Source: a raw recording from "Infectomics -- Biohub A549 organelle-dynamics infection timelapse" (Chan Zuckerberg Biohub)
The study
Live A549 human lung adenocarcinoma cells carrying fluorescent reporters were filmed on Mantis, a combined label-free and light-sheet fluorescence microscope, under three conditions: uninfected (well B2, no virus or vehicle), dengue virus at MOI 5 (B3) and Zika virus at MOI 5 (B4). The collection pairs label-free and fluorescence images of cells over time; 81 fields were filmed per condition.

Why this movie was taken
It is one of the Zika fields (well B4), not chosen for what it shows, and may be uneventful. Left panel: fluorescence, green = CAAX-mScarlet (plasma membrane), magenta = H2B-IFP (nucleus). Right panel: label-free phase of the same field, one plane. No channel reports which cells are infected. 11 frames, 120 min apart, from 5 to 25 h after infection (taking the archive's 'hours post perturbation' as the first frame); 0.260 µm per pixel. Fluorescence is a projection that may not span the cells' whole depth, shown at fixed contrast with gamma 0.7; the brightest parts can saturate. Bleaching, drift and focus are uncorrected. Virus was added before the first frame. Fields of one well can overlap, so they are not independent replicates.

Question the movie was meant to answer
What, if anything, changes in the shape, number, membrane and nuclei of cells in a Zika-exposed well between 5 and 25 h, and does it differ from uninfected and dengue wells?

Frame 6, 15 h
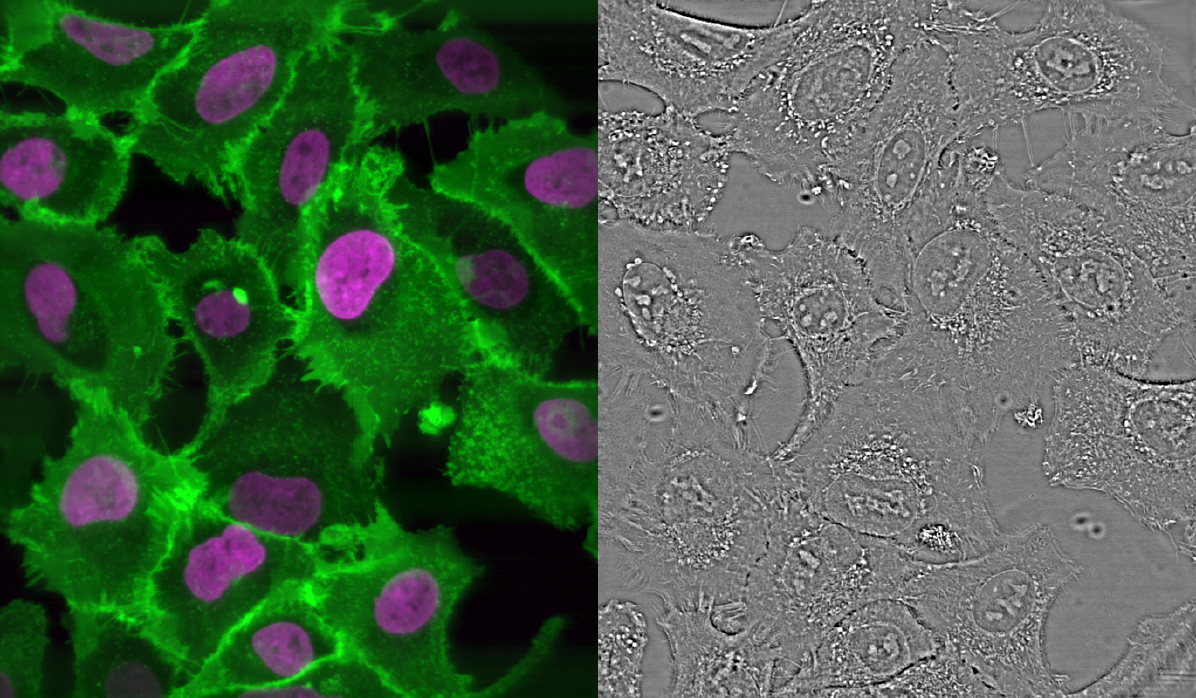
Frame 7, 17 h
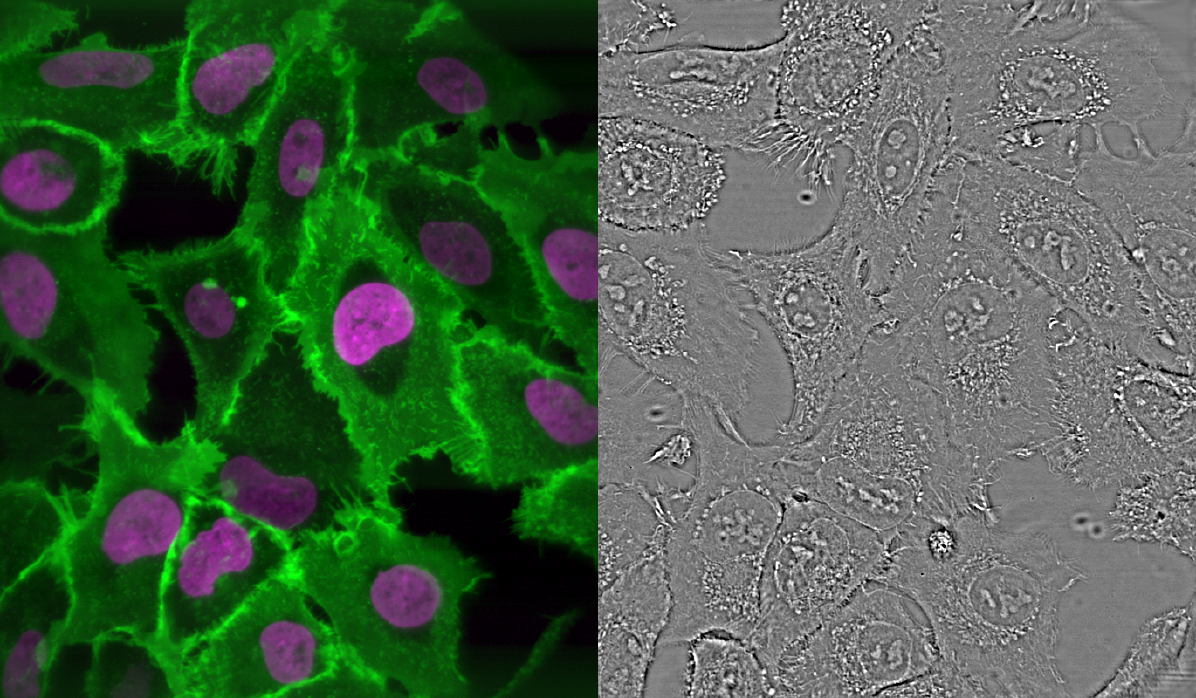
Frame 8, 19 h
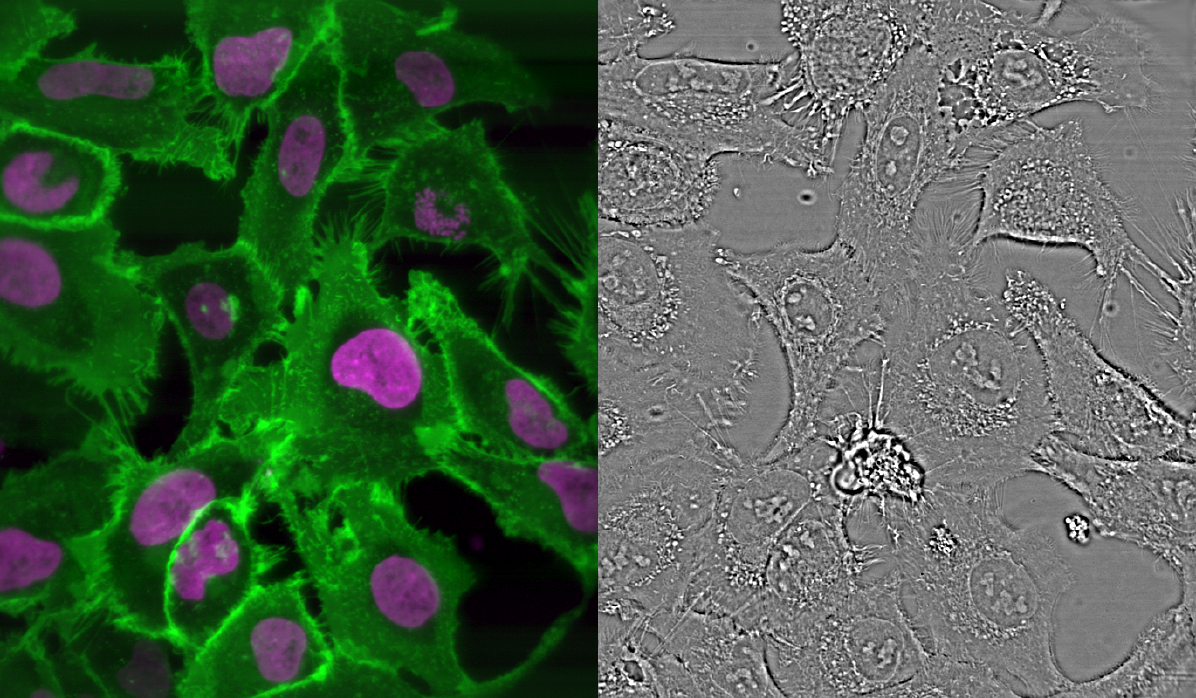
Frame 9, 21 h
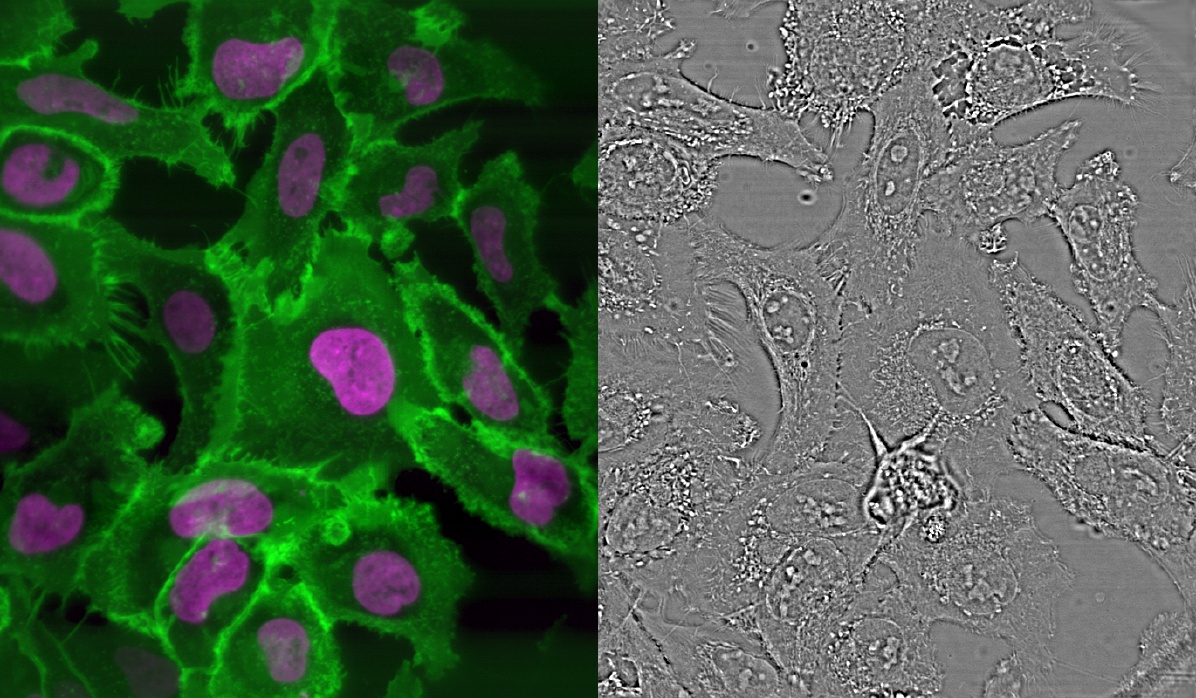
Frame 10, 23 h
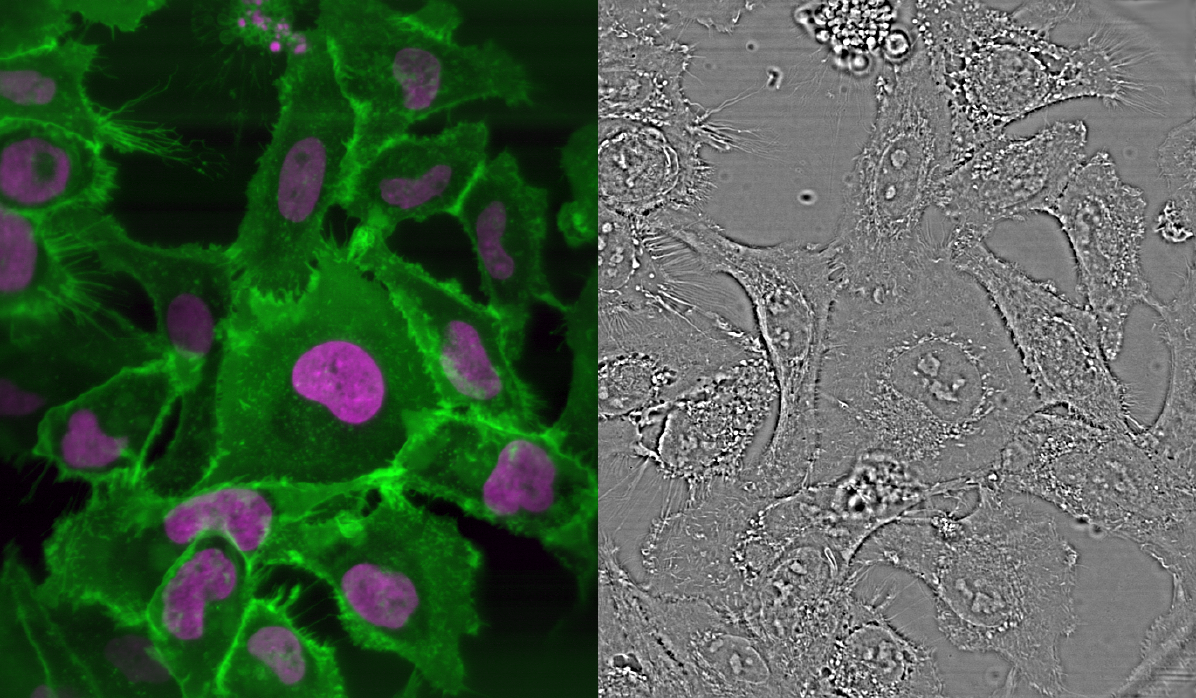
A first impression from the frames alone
A nucleus wraps around a CAAX-containing core and closes into a ring without the cell dying. Seen: the nucleus has a shallow notch at 15 h, a deeper one at 17 h, a C-shape at 19-21 h and a ring in projection at 23-25 h. Faint CAAX signal fills the hole, and the chromatin shows neither mitotic condensation nor fragments. The change goes one way over about 8 h, unlike the dents that come and go elsewhere. Known: centrosome-directed forces can make ring nuclei in other cells, and Zika replication compartments can enclose the centrosome (PMC13517270). Inference: a juxtanuclear compartment is pulled into, or grows within, the notch until the nuclear arms meet. It could be viral, Golgi or centrosomal, and uninfected nuclei also carry dents.

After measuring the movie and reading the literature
One nucleus closes into a ring
In one cell of a Zika-exposed well, a notch in the nucleus deepened and then closed at its mouth over about eight hours, leaving a DNA-poor hole as seen in projection; nothing in the movie shows whether the virus, or even an infection of that cell, was responsible.

One cell at the left edge of this Zika-exposed field reshapes its interphase nucleus. At 15 h the nucleus is nearly round with a dim cap on one side, beside CAAX-bright puncta. By 19 h that side is a wedge holding about 8% of the nucleus's own H2B level. The mouth then fills: from 19 to 25 h the weakest point of the rim goes from 0.08 to 0.12, 0.55 and 0.85, while the hole stays at 0.05-0.09. At 23 and 25 h the outline is a closed ring in projection, around a 6-7 µm hole. There is no mitotic condensation, and no fragmentation by 25 h, where the movie ends. Vacuole-like rings gather beside the nucleus from 21 h.

The count is one cell. Voids of this size occur in 2 of 145 nucleus-frames here, both this cell, and in none of 688 from two other Zika, two uninfected and one dengue movie. One event cannot tie closure to Zika.

Three tests the claim needs could not be run: depth, infection and compartment identity. The image is a projection, and a deep cup turned toward the viewer could have produced the ring. A test that could be run was weak: CAAX in the hole exceeds the chance range of intact nuclei at 21 and 25 h but not at 19 and 23 h, and it is no brighter than cytoplasm. 'CAAX-containing core' is therefore overstated. Phase texture in the hole is nearer nucleus than cytoplasm, which also goes against a cytoplasmic core.

Notches themselves are ordinary. An uninfected nucleus keeps a deep one with CAAX vesicles in its mouth from 17 to 25 h, and another has a cleft as deep as this hole (0.11). Concave nuclei rise in this field from 0/24 to 13/29 nucleus-frames, but not in the other two Zika fields (8/45 to 5/37) or the uninfected fields (11/54 to 6/54).

The best reading is a juxtanuclear compartment indenting the nucleus until its arms meet or overlap. That is an inference, and a viral identity is a further one. It is plausible because Zika is reported to build a compartment around the centrosome by 24 h with a concave, bean-shaped nucleus beside it (PMC8699624), and in A549 its replication vesicles gather on one side of the nucleus (PMC13288479). Toroidal nuclei enclosing cytosolic components are known too, linked to chromosome missegregation (PMC10822581). What I did not find in print is a live interphase sequence from notch to ring in a flavivirus-exposed cell. The result is one well-documented case of a known deformation that goes further than the bean shape. The raw z-stack would settle hole versus cup; staining for dsRNA and centrosome would test the rest. No paper comes with the record.

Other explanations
Probabilities are not exclusive.
1. Deep cup or fold turned toward the viewer, so that closure is a projection effect (about 40%). For: projection only; intermediate H2B at 17 h; dim bridge at 23 h. Against: the rim rises to 0.85 while the hole stays at 0.05-0.09, though a cup with a thin floor could do the same.
2. Ordinary uninfected-type Golgi/centrosome notch of A549 (about 35%). For: an uninfected notch with CAAX vesicles lasts from 17 to 25 h; another uninfected nucleus at 23 h has a cleft reaching 0.11 of its own H2B, as deep as this hole; uninfected concavity is 11/54 at 5-7 h and 6/54 at 23-25 h. Against: no uninfected notch closed.
3. Vacuole or pre-death stress body pressing in (about 15%). For: vacuole-like rings beside the nucleus and dying neighbours. Against: no vacuole outline inside the hole in phase.
4. Chromatin-free intranuclear body (about 10%). For: phase texture of the hole (SD 37-43) is nearer nucleus (35-37) than cytoplasm (46-68), and CAAX there is only marginally above nuclear levels. Against: the hole opens to the nuclear edge at 17-21 h.
5. Neighbouring cell's process pressing on or covering the nucleus (about 5%). For: an uninfected cleft lies beside a CAAX-bright ridge. Against: no such ridge crosses this hole.
6. Mitotic-error toroidal nucleus (about 3%). Against: it forms in interphase from a near-round nucleus.
7. Shading, saturation or segmentation artefact (about 2%). Against: it follows the cell for six frames; CAAX does not darken with H2B.

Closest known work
PMC8699624 (passages read): nearest. By 24 h Zika forms a toroidal ER viroplasm beside the nucleus around the centrosome in SNB19 cells, and the nucleus is 'typically distorted into a concave bean-like shape'; dengue is slower (48 h). Same: virus, timing, concave nucleus. Differs: there the viroplasm is the torus; the passages read give no nucleus closing into a ring and no time course of nuclear shape. Its Figure 1 and Movie S1 captions suggest they show the bean nucleus (not viewed). What is left as new: the closure, in one cell.
PMC13288479 (passages read): Zika and West Nile replication vesicles cluster on one side of the nucleus as aggresome-like bodies at the microtubule-organising centre in A549, the cell line here; no ring nucleus in the passages read.
PMC13517270 (passages read): NS3 alone builds a similar juxtanuclear compartment; no nuclear ring in the passages read.
PMC10754076 (passages read): live imaging of Zika compartments converging at the nucleus; no nuclear shape result in the passages read.
PMC10822581 (passages read): toroidal nuclei with a void enclosing cytosolic components, a chromosomal-instability marker in many lines; tied to missegregation, not interphase notch closure.
PMC3447744 (search opening only): cytomegalovirus makes kidney-shaped nuclei wrapping a juxtanuclear assembly compartment; different virus, no ring mentioned there.

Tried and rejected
- CAAX core test against random discs in intact nuclei: exceeds the null's 95th percentile at 21 and 25 h but not at 19 and 23 h. A core is therefore not claimed.
- First hole/concavity detector: recovered the target; other hits were mostly small dark spots or touching nuclei. Only the 25 h shape candidates were checked in a gallery. The stricter 200 px test found this cell plus one false positive.
- Median solidity and fraction below 0.9 did not separate conditions (0.034-0.112 Zika, 0.068-0.101 uninfected, 0.155 dengue, merges included).
- Concavity rises in this field only. Nucleus-frames repeat cells, and this field was examined because of the finding, so no well-level claim is made.
- The first uninfected gap-depth script often measured outside the gap; replaced by a profile between the two lobes at 23 h (0.11).
- Not possible here: z-stacks, stains, drug tests, all 81 fields, onset before 15 h.

